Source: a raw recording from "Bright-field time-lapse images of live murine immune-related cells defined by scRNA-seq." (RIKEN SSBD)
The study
The depositors filmed single live mouse cells, then isolated them with an automated cell picker and assigned each a type by single-cell RNA sequencing. One set covers three cell lines (T cell, leukemia, hematopoietic progenitor), the other primary blood mononuclear cells. This file belongs to the cell-line set, apparently imaged as a mixture (inferred from the file name).

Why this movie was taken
It is one of many recordings in a collection linking label-free images to sequenced cell types; it was not chosen for a particular event and may be uneventful. The target cell was typed as leukemia line. Greyscale bright field, one focal plane, Nikon Ti2-E, 20x objective; brightness is optical contrast and depends on focus, not a reporter. 30 frames, 1 min apart, 0 to 29 min. The field is a 32 x 32 µm crop, enlarged 4x to 0.08 µm per pixel, with fixed contrast. The crop appears to be re-centred on the cell in each frame (inferred), so travel across the dish cannot be read. Any other cell in view is of unknown type, and nothing in the frames is labelled. No treatment is recorded; medium, temperature and substrate are unknown.

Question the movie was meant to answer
No specific question is stated; what do the shape, outline and internal texture of this cell look like over 29 min, and do they change?

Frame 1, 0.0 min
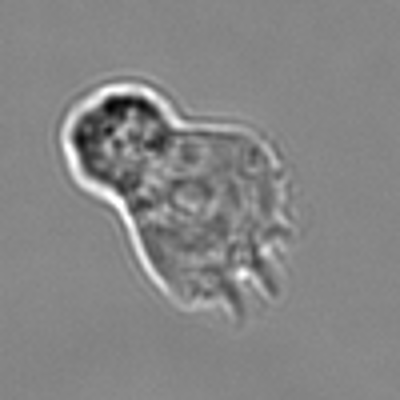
The subject is one live mouse cell, later typed by single-cell RNA sequencing as belonging to a leukemia line. In blood-lineage cells generally, branched actin pushes a flat leading edge forward, while myosin II contracts the cortex and gathers cytoplasm and organelles into a thicker rear, the uropod. The recording asks whether this cell's shape, outline and internal texture hold or change over 29 minutes without labels.

At the start the cell is strongly polarised and partly spread, about 23 µm long. One end is a compact, granule-packed knob about 8 µm across; its strong edge contrast suggests it is thick and rounded. A broad body opens from it through a shallow neck, with fainter contrast that suggests it is flatter, probably because it adheres to the dish. The far margin carries folds and short, finger-like projections of a micron or two, which are probably actin-based ruffles and filopodia, though retraction fibres would look similar.

The knob is plausibly a uropod, but it could also be an unspread part of the cell body or a second cell pressed against it; the outline runs smoothly across the neck, favouring a single cell. A ring about 3 µm wide in the body could be a vacuole or a nucleolus. One frame cannot show which end leads.

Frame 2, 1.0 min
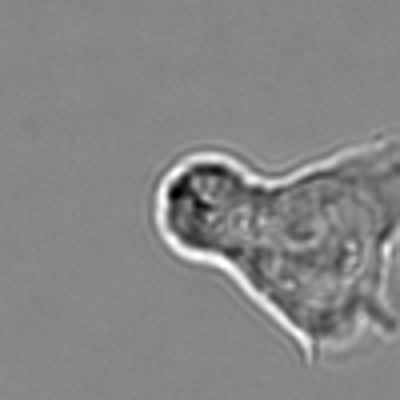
The cell is rapidly remodelling its spread end while keeping its polarity, which suggests strong adhesion and protrusion at one end and contraction at the other. Within a minute the ragged, spread body has become a fan with two drawn-out corners, one tapering to a fine spike and the other running out of view. The sides between knob and corners are now straight or concave, as expected of a cortex under tension between attachment points. Actin-driven protrusion probably extended the corners while myosin II pulled the sides taut, though a corner could also be a fibre left by a retracting margin.

The knob is slightly narrower, by just under 1 µm, and granular cytoplasm runs unbroken through the neck, strengthening the single-cell reading. So small a change need not mean that cytoplasm was squeezed forward. A ring in the body persists, probably the same structure.

The knob has moved about 9 µm in the crop, spread end first, but it now sits at the crop's centre. The shift is therefore explained by re-centring on the knob and gives no evidence about travel or about which end leads.

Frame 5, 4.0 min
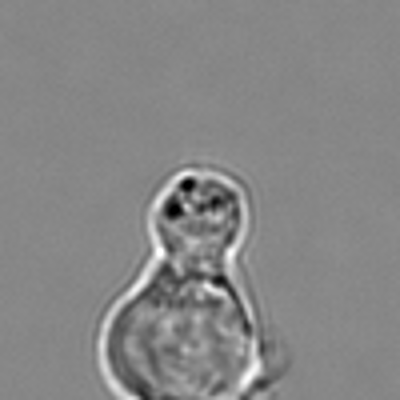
The larger body abandons its stretched fan within a minute, rounds up, and then swings around the knob. Its drawn-out corners give way to a nearly spherical body 11-12 µm across, as expected if adhesions release and cortical myosin II tension dominates, although rapid bleb-like swelling could also round it. A small irregular projection remains on its flank. The axis turns modestly at first, then by roughly 65° in the last minute. The knob's dark granules stay mostly at the pole away from the body, suggesting that the two parts turn as a mechanically linked pair.

A dark, vesicle-like spot sits in the neck itself at 2 and 3 min, as expected of cytoplasm shared by knob and body. At 3 min a curved edge marks the near side of the rounded body, while one outer margin still bridges the neck. Another cell of this line, with the same knob, shows the same arc when its body rounds up, so the arc is probably the thick body's own margin or a cortical fold. Two touching cells remain possible, but in a separating T-cell pair from the same collection a bright line crosses the whole contact, which is not seen here. Nothing establishes division.

The crop follows the knob, so travel cannot be read.

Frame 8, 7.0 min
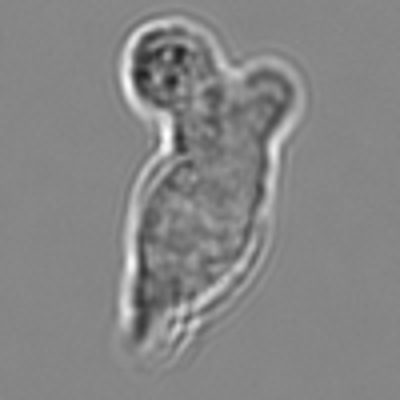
The cell keeps reshaping its spread body, withdrawing one protrusion and making another elsewhere, so its protrusive regions are not fixed. By 5 min the flank projection has sharpened into a spike. A minute later it has withdrawn and that flank bulges smoothly. By 7 min the body is elongated, with a blunt lobe about 5 µm wide beside the knob and a tapered, folded far end, perhaps a retracting or still-attached margin. The lobe's smooth, granule-poor outline suggests cytoplasm pushed into a bleb by myosin II-driven pressure, although an actin-filled pseudopod could look the same.

The curved boundary at the neck is gone by 5 min, and at 7 min granular cytoplasm runs from knob to body, again favouring one constricted cell. A protrusion this close to the knob does not rule out a uropod: another cell of this line pushed out a similar lobe beside its knob while a long fibre still trailed from the knob's outer end. No such fibre is visible on this cell, so its rear is inferred only by resemblance.

The crop no longer stays on the knob, and the body was cut off earlier, so neither travel nor the full lengthening can be measured.

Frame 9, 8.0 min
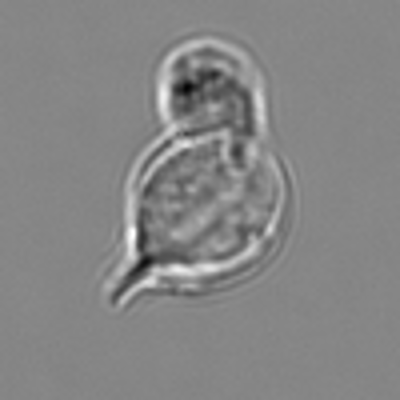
The body contracts and rounds up again within a minute, probably as myosin II tension draws it in faster than its far margin can detach. The elongated body becomes a near-sphere about 12 µm across, and overall length falls from about 27 to 22 µm. The folded far end narrows to a stalk about 4 µm long, probably membrane still held at its tip as the margin withdraws, although a new protrusion could look similar. The blunt lobe beside the knob is gone; blebs elsewhere typically retract over 1-2 min [PMC4632591], so its short life fits a bleb, but a pseudopod could also withdraw this fast.

A sharp boundary again crosses most of the neck, with a dark peg, 1-2 µm wide, reaching from the knob into the body at one side. Having accompanied rounding at 3-4 min too, the boundary could be the rounded body's own margin or a cortical fold deepened by contraction, with the peg a remaining cytoplasmic passage or a vesicle within it. The boundary stops at the peg instead of crossing the whole neck, which favours one cell, though two cells pressed together, one indenting the other, remain possible. The knob's dark granules have also regrouped, though focus may contribute.

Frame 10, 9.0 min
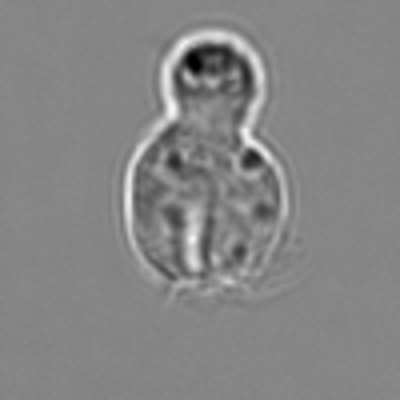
The cell reopens its neck and loses its far stalk within a minute, consistent with a cortical fold relaxing while a held margin lets go or is drawn in. Knob and body now share a smooth outer contour, and evenly textured cytoplasm fills a neck 5-6 µm wide. This second disappearance of the boundary favours one constricted cell with a transient fold, although a focus shift could hide a contact between two cells.

The 4 µm stalk has given way to a ragged far margin with a faint thin fringe on one flank, probably new ruffling or remnants of the retracted edge. The body stays about 12 µm across, so it has not respread.

The knob's darkest material caps its outer end, leaving the neck granule-poor. Several dark spots about 1 µm wide, possibly vesicles or granules, now stand out in the body. One lies close to the earlier peg's position, so that peg may have been a vesicle rather than a cytoplasmic passage. A bright axial streak could be a surface fold or nuclear groove.

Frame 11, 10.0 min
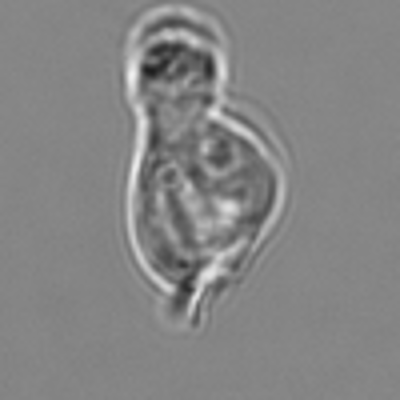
The cell lengthens again, from about 22 to 26 µm, reshaping both poles at once. A clear, granule-free cap about 2 µm deep covers the knob's outer end, and an inner arc separates it from the granules. This could be a bleb with the old cortex still beneath it, or an actin-rich protrusion that excludes organelles, although defocus at a rounded edge may exaggerate the cap. At the opposite pole, the ragged margin draws into a folded stalk about 3-4 µm long, probably gathered by myosin II or held by adhesion.

Neither change shows which pole leads. Another cell of this line carries the same granule-packed knob, trails a long fibre from its outer end, and once bore a thin clear layer there. Clear caps and far-end spikes are therefore compatible with a knob that is the uropod, where other leukocytes gather lysosomes [PMC8184920, PMC13503823].

The neck stays open, its outline straightened on one flank and sharply notched on the other, and cytoplasm remains continuous, supporting one cell. Two rimmed, dark-centred bodies, probably vesicles or vacuoles, lie in the upper body. The axial streak has broken into oblique bands, favouring a fold over a fixed nuclear groove.

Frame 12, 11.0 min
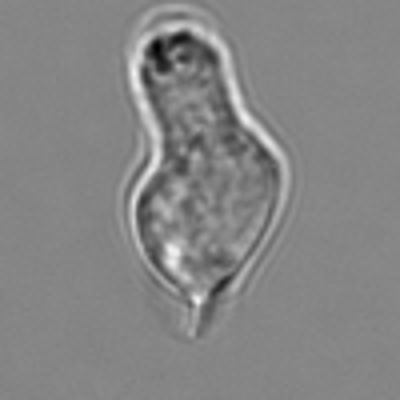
The cell widens its neck into a column, as if cytoplasm is flowing between body and knob while the far margin gathers. The neck widens by 1-1.5 µm to about 7 µm, and granular cytoplasm now fills it without a boundary, making the knob a broad column and further favouring one cell. On one flank the sharp notch relaxes; on the other a deeper indentation forms about 3 µm nearer the far stalk. This could be a cortical constriction shifting along the cell as cytoplasm passes it, as in other amoeboid leukocytes, or simply a new local contraction.

Dark granules now reach the knob's strong edge. The clear cap survives only as a faint outer arc, so a bleb may have filled or flattened, or the cap was partly defocus. The far stalk has narrowed to about 1 µm wide, probably myosin-gathered or still tethered. Overall length barely changes.

The oblique bands and rimmed bodies give way to fine granularity, so the bands were probably surface folds, though a focus shift could hide both.

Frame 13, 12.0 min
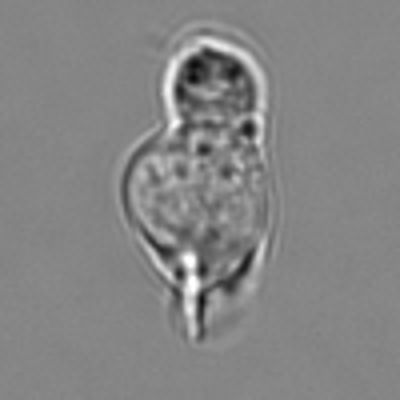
The cell reverses the previous minute's shape change: its granule-rich column shortens and rounds back into a knob, probably as cortical tension returns cytoplasm to the body. The broad column, about 10 µm long, becomes a knob of about 7 µm, while the body lengthens from about 11 to 13 µm and overall length changes little. The neck itself stays about 7 µm wide, so the knob shortens without being pinched. The sharp notch now lies closer to the knob's tip, so the travelling constriction suggested at 11 min looks unlikely.

A faint, broken transverse line crosses the neck. It probably marks a shallow cortical fold, though a seam between two cells remains possible. Several dark spots about 1 µm wide, probably vesicles, reappear in the upper body, the clearest on the neck's straighter flank; the body's altered edge contrast suggests that focus contributes.

The far stalk persists at similar length but appears thicker, its ridge now running onto the body, as expected of gathered membrane under tension. A faint fringe beside it may be a thin membrane sheet.

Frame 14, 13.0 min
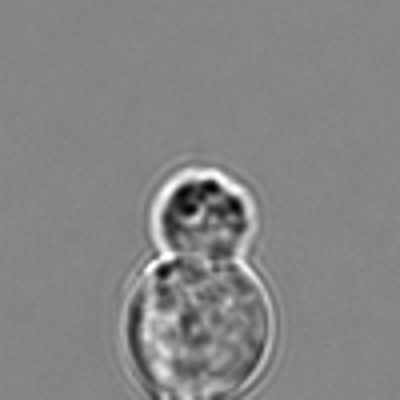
The cell narrows its neck from both sides, consistent with a ring of actomyosin tension now acting around most of the circumference. The formerly straight flank has developed a notch opposite the existing one, and the neck narrows slightly, from roughly 7 to 6 µm. Knob and body keep nearly the same widths, so this is a local constriction rather than general shrinkage. A thin arc crosses only part of the neck while granular material seems to continue beside it. That favours a partial cortical fold, but two pressed cells remain possible.

Dark granules crowd the knob's outer half, below a slightly dimpled cap. A dark, vesicle-like spot now sits at the body's shoulder on the opposite flank from the prominent one at 12 min. The cell may have rolled about its long axis, or a different vesicle may have come into focus.

The far stalk and the body's far end lie outside the crop, so stalk retraction, total length and travel cannot be judged.

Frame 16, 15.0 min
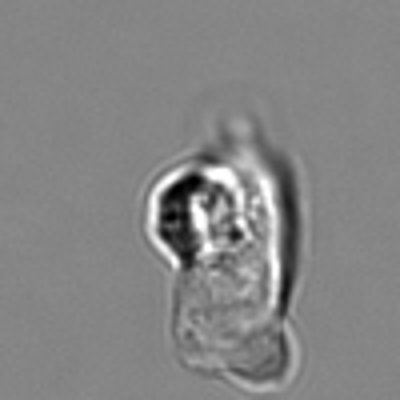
The larger body abandons its rounded form and pushes past the knob, bending back alongside it. At 14 min the neck still seems open, with granular material across it and a dark vesicle-like spot on one flank, while the body broadens asymmetrically. A minute later the body is a column about 9 µm wide. A strip of it about 2 µm wide runs alongside the knob to a blurred tip roughly 3 µm beyond, probably a protrusion raised or lowered out of focus.

The knob keeps its size, about 8 µm, with a strong edge on its free side and around part of the overlap. That edge is missing at its base, where granular material meets the column. Viewed alone, this could be two cells, one crawling past the other. One cell folded over itself fits at least as well, because the neck was open a minute earlier and another knobbed cell of this line also sends lobes back beside its neck and knob. Full engulfment is not shown.

The stalk is not seen, and a smooth lobe about 5 µm wide, a probable bleb or pseudopod, occupies the body's far end.

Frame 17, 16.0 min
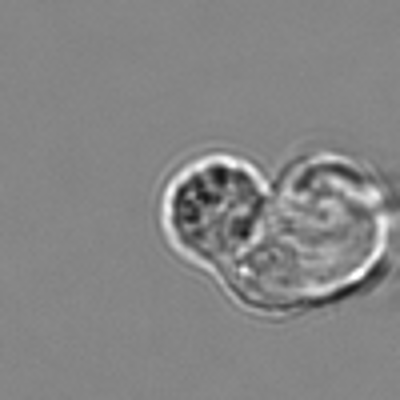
The larger body retracts from alongside the knob and rounds up, ending the partial wrap within a minute, as expected if its protrusion loses hold and cortical myosin II tension takes over. The column becomes a broad ovoid about 13 µm across, and its axis swings by roughly 50° toward the flank along which its strip had run. A curved, dark-backed lobe beside the notch could be a bleb or folded membrane, and a blurred projection remains at the far end, probably a protrusion or held fibre out of focus.

The knob stays about 8 µm wide, its darkest granules mostly opposite the body and one cluster near the contact. If these are the same granules, the body may have pivoted around a knob that turned little, as a cell with a flexible neck could do.

A boundary curves inward from the deep notch but fades toward the opposite flank, where one smooth outline spans both parts. A boundary that stops partway fits a cortical fold in one bent cell better than a contact between two, without excluding tightly apposed cells.

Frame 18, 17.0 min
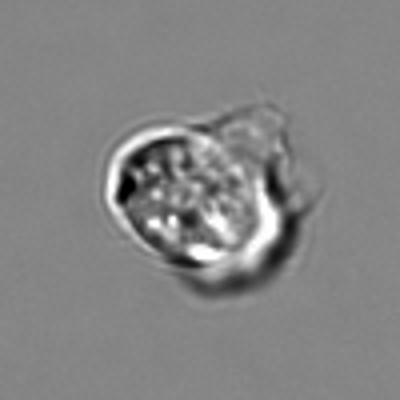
The cell draws its two-part form into one compact ovoid within a minute, probably as cortical myosin II tension gathers the body and cytoplasm spreads back through the former neck. The notch and internal boundary are gone. A strong edge surrounds most of an ovoid about 13 by 11 µm, with coarse granules throughout instead of mainly in the knob. One very dark patch still sits at the outer pole, perhaps the remnant of the knob's granule cap.

This favours one cell with a reversible constriction, but does not settle it. The projected area has fallen, and a blurred, dark crescent lies along the flank opposite that pole, so material may be stacked above or below focus. A knob cell riding over its neighbour could look similar, and that overlap could produce some of the coarse texture.

A pale, folded lobe about 5 µm wide and a fine spike remain at the margin. They are probably a thin ruffle and a filopodium or retraction fibre, so rounding is incomplete.

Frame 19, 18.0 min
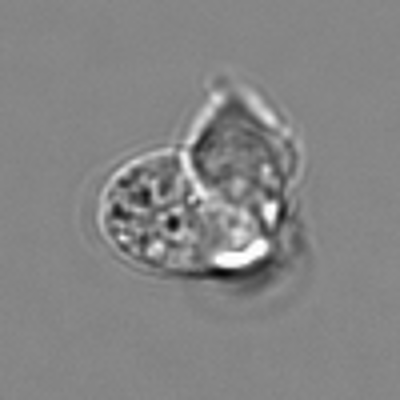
The cell undoes its compaction within a minute, pushing a large body back out and re-forming a cleft, so the rounding at 17 min was a brief contraction. The pale lobe about 5 µm wide has become a pointed body about 9 µm across with straight sides and a small bead at its apex. Actin-driven protrusion with cytoplasm following probably enlarged it, while tension toward an attached tip would straighten its sides. The blurred crescent on the far flank has shrunk as this body appeared, so some of it may simply have unfolded from above or below focus.

A sharp boundary about 4 µm long runs inward from the new notch and then ends, with granular material continuing past it. That fits a partial cortical fold in one cell. Dark granules and a rimmed, vesicle-like spot about 1 µm wide occupy mainly the former knob side, while the pointed body is finely textured. This difference re-emerges so readily that the mixing I proposed at 17 min now looks doubtful. It need not mean two cells, since one polarised cell can hold its organelles at one pole, but an attached pair remains possible.

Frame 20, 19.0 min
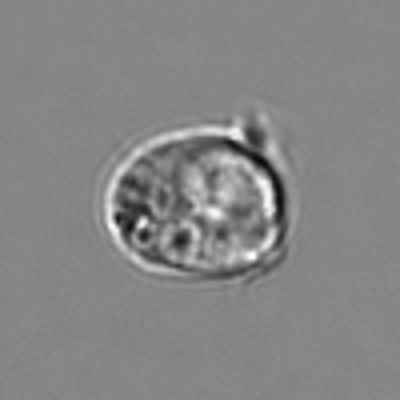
The cell gathers itself back into one ovoid within a minute, repeating the compaction of 17 min, so it seems to alternate between contraction and protrusion rather than rounding up for good. The pointed body and cleft have given way to a smooth ovoid about 14 by 12 µm, probably as cortical myosin II tension draws the protrusion in. A blurred stub 2-3 µm long remains on the former body's side and could be a retracting tip or a ruffle out of focus.

The whole outline covers about 15% less area than a minute ago, and less than at 17 min once the crescent and lobe are counted there. The cell has therefore become thicker, or its parts partly overlap in depth, as the heavy double edge beside the stub also suggests. The single smooth outline favours one cell but does not show that the two parts have merged.

Contents stay polarised: dark granules crowd the pole away from the stub, and the half nearer it is paler. Two rimmed, dark-centred bodies about 2-3 µm wide, probably vesicles or vacuoles, lie along one flank; the larger is plausibly the spot seen at 18 min, enlarged partly by focus.

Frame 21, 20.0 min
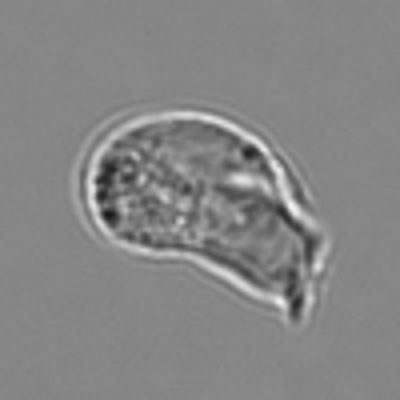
The cell stretches out again within a minute, this time as one tapered body with no cleft, so the contraction of 19 min has relaxed as the earlier ones did. It lengthens from about 14 to 20 µm and its projected area rises by about 40%, so it flattens as well as elongates. A smooth, rounded end about 11 µm across narrows into a blunter part ending in a folded margin about 6 µm wide, with a dark peg at one corner. The straightened flanks suggest cortical tension toward that margin, which is probably held by adhesion; it could be a newly advancing edge or one being gathered in.

One outline encloses both parts, and fine granules grade from the broad end into the paler, narrow one. This strengthens the single-cell reading, although an oblique line about 5 µm long from the margin could be a fold or a remaining seam. The darkest granules still cap the broad pole, so polarity survived the compaction.

The large rimmed bodies I called vesicles at 19 min have given way to fine granules, so they were probably small granules enlarged by defocus.

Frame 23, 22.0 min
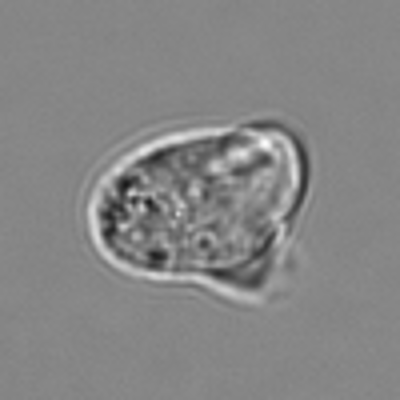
The cell gathers its folded end into a stalk, then reopens that end within a minute, while the granule-rich pole stays comparatively steady. At 21 min the 6 µm margin has collapsed to a stalk about 3 µm long in front of a fuller body, as expected if cortical tension draws in a margin that is still held at its tip; this supports the held margin suggested at 20 min. By 22 min the stalk is gone. A smooth, dark-backed lobe about 8 µm across, a probable bleb or new pseudopod, fills one side of that end, beside a clear, triangular web. An inner arc separates the web from granular cytoplasm, so it is probably thin, organelle-free membrane, either stretched by adhesion or newly protruding. A pole that makes and withdraws protrusions while the granules stay at the other resembles a leukocyte front opposite an organelle-rich uropod, though travel is not visible here.

The oblique line is absent at 21 min and one outline encloses the granular cytoplasm, favouring a fold over a seam, though another streak appears near the new lobe. Dark granules still cap the broad pole, so internal polarity outlasts these changes in the far end.

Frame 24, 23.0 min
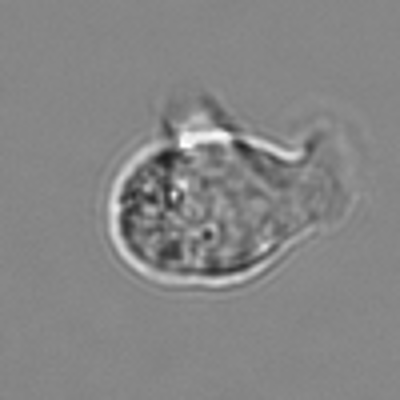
The cell replaces its lobe and clear web with two faint, poorly focused protrusions within a minute, so its cortex is active at two sites at once. The dark-backed lobe has gone, and the flank beside the former web is now smoothly convex, as expected if tension drew both in. The far end instead narrows, then flares into a pale fan about 5-6 µm across. A second projection, about 5 µm wide at its base and 3 µm tall, rises from a flank that was smooth before. Both are probably actin-rich ruffles lifted out of focus, although the fan could be a retracting rear and the flank projection a bleb. The intense band at the latter's base may be a steep cortical fold.

Dark granules still crowd the broad pole. A rimmed spot and a neighbouring dark patch keep nearly the same arrangement, so the interior hardly turned. The spot's persistence suggests a real vesicle or granule, whose rim may still be optical. No seam crosses the body, favouring one cell.

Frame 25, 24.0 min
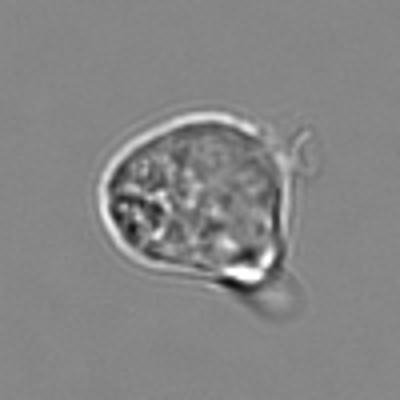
The cell pulls itself into a compact, rounded-triangular form, another contraction in the cycle that began at 17 min, while one corner still protrudes. Its length falls from about 19 to 15 µm and it broadens from about 12 to 14 µm, so cytoplasm has probably been drawn back into the body by cortical myosin II tension. The pale fan is gone, and a curved filament 2-3 µm long stands near its former site. This filament is plausibly a retraction fibre, which would make the fan a withdrawing margin, but a filopodium would look similar.

The flank projection has also disappeared, leaving a smooth convex edge. A blurred lobe about 5 µm wide now projects from the opposite side, with a similar intense band at its base. It could be a new bleb or ruffle, or the old projection carried round as the cell rolled about its long axis. Loss of the rimmed spot allows rolling, though refocusing could also hide it. Dark granules still favour the same pole, and no seam is visible.

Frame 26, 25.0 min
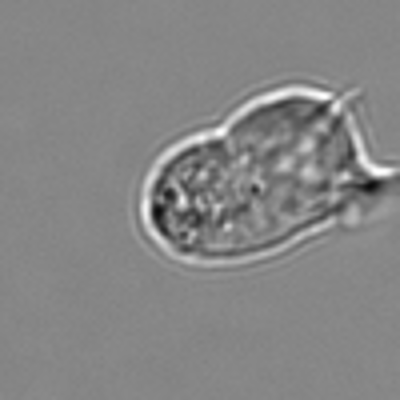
The cell ends its contraction within a minute and stretches again, drawing out a process at the corner that was already protruding at 24 min. Its visible length grows from about 15 to more than 20 µm as the main body narrows to 10-11 µm. The blurred lobe has given way to a process several micrometres long that leaves the crop, so its tip and the full length are unseen. Actin-driven extension of the lobe is plausible, but a tether drawn out as the body pulls away would look similar.

The margin between this process and a straight spike 2-3 µm long is now concave, as expected of cortex under tension between two held points. The spike is probably the earlier curved filament, pulled taut, which favours a retraction fibre over a filopodium.

A shallow notch returns on one flank only, and granular cytoplasm passes it without a seam, again favouring one cell with a partial cortical fold. Dark granules still crowd the pole opposite the process, so internal polarity survives another cycle.

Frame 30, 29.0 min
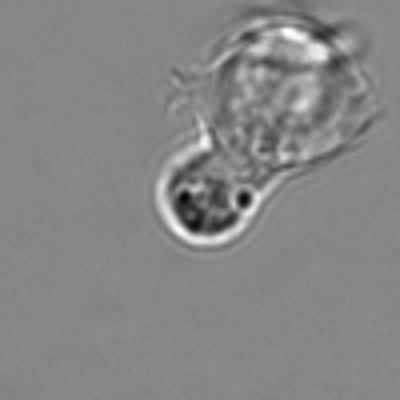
The cell spreads, then pulls back into knob and body, repeating its cycle of protrusion and contraction. By 26 min the process seen at 25 min has shortened to a spike about 3 µm long. The far end is a broad, flat-looking fan with a hooked projection at its other corner, as expected of membrane stretched between attachment points. Within the next minute the body rounds up and its axis swings roughly 35° around the knob, probably as those attachments release and cortical tension takes over.

A sharp arc crosses the neck at 27 min, then largely fades by 28 min as granular material fills the neck. Its return with rounding, as at 3 min, fits the rounded body's own margin or a cortical fold; the same arc appears in another knobbed cell of this line, though two pressed cells remain possible. At 29 min fine ragged strands fringe the 12 µm body, probably retraction fibres or new ruffles; its blur suggests that it sits at a different height from the knob.

Two dark spots keep their spacing in the knob over the last minute, so they are probably real vesicles or granules. This granule-rich pole outlasts every shape change. It is probably the uropod, by resemblance to that other cell, whose knob trails a fibre, but no fibre or travel shows it here.

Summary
The cell, from a leukemia line, remodels its surface minute by minute while keeping a granule-rich pole distinct from a paler, changeable body. Actin-driven protrusion and adhesion probably spread the body, and myosin II tension in the cortex probably gathers it back; neither protein is labelled.

The spread body at 0 min becomes a two-cornered fan at 1 min, then rounds up and swings around the knob by 4 min. At 8 min it contracts again, leaving a stalk, and at 9 min the neck opens without a boundary. The neck widens to about 7 µm at 11 min and narrows slightly at 13 min. At 15 min the body bends back alongside the knob, and by 17 min both share one outline.

Compact forms at 17, 19 and 24 min alternate with protruding or stretched ones at 18, 20 and 25 min; the cell covers least area at 19 min. Knob and body return by 27 min, and at 29 min ragged strands fringe the body. The cell does not visibly complete division, engulfment or lysis.

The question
The movie partly answers the question. It clearly shows that shape and outline change throughout: spread with a knob at 0 min, constricted at 9 min, overlapping at 15 min, a single tapered form at 20 min, and knob and body again at 29 min. Internal texture is less secure. Dark granules favour one pole through most changes, but rings, streaks and spots come and go, and a single focal plane cannot separate organelle movement from folding or refocusing. Smooth continuity at 9, 11 and 20 min favours one constricted cell. Another cell of this line in the collection has the same granule-packed knob, open neck and transient arc, so the shape is not peculiar to an attached pair; the overlap at 15 min keeps that alternative open. Re-centring and cropping prevent judgement of travel, so front and rear are inferred only by resemblance.

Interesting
First, the granule-rich pole survives repeated compaction. It is probably a uropod: lysosomes gather there in migrating dendritic cells and T cells and promote myosin II activity [PMC8184920, PMC13503823], and the similar cell of this line trails a long fibre from its knob. This cell shows no such fibre, so I am fairly sure of the persistence and moderately sure of the identity. Dyes for nucleus, mitochondria and lysosomes, with tracked migration, would show what is held there and whether it trails. Not every cell of the line looks like this; two others filmed stayed round for 29 min.

Second, the body alternates between contraction and protrusion, often within a minute or two. This could reflect cortical excitability or repeated failure of adhesion. The reversals are clear, but blebs elsewhere expand in 10-30 s and retract in 1-2 min [PMC4632591], so one frame per minute misses steps and cannot establish a rhythm. Imaging every few seconds with actin and myosin reporters, on adhesive and non-adhesive surfaces and with myosin inhibited, would test this.

Third, the neck boundary repeatedly appears and fades. I favour the rounded body's own margin or a cortical fold in one cell: the line tends to appear when the body rounds, and it is partial or lies inside a shared outline, whereas touching T cells in the collection show a bright line across the whole contact. An attached pair could put two transcriptomes in one picked sample, so it still matters. Three-dimensional membrane and nuclear imaging, plus photobleaching of a cytoplasmic dye across the neck, would decide.

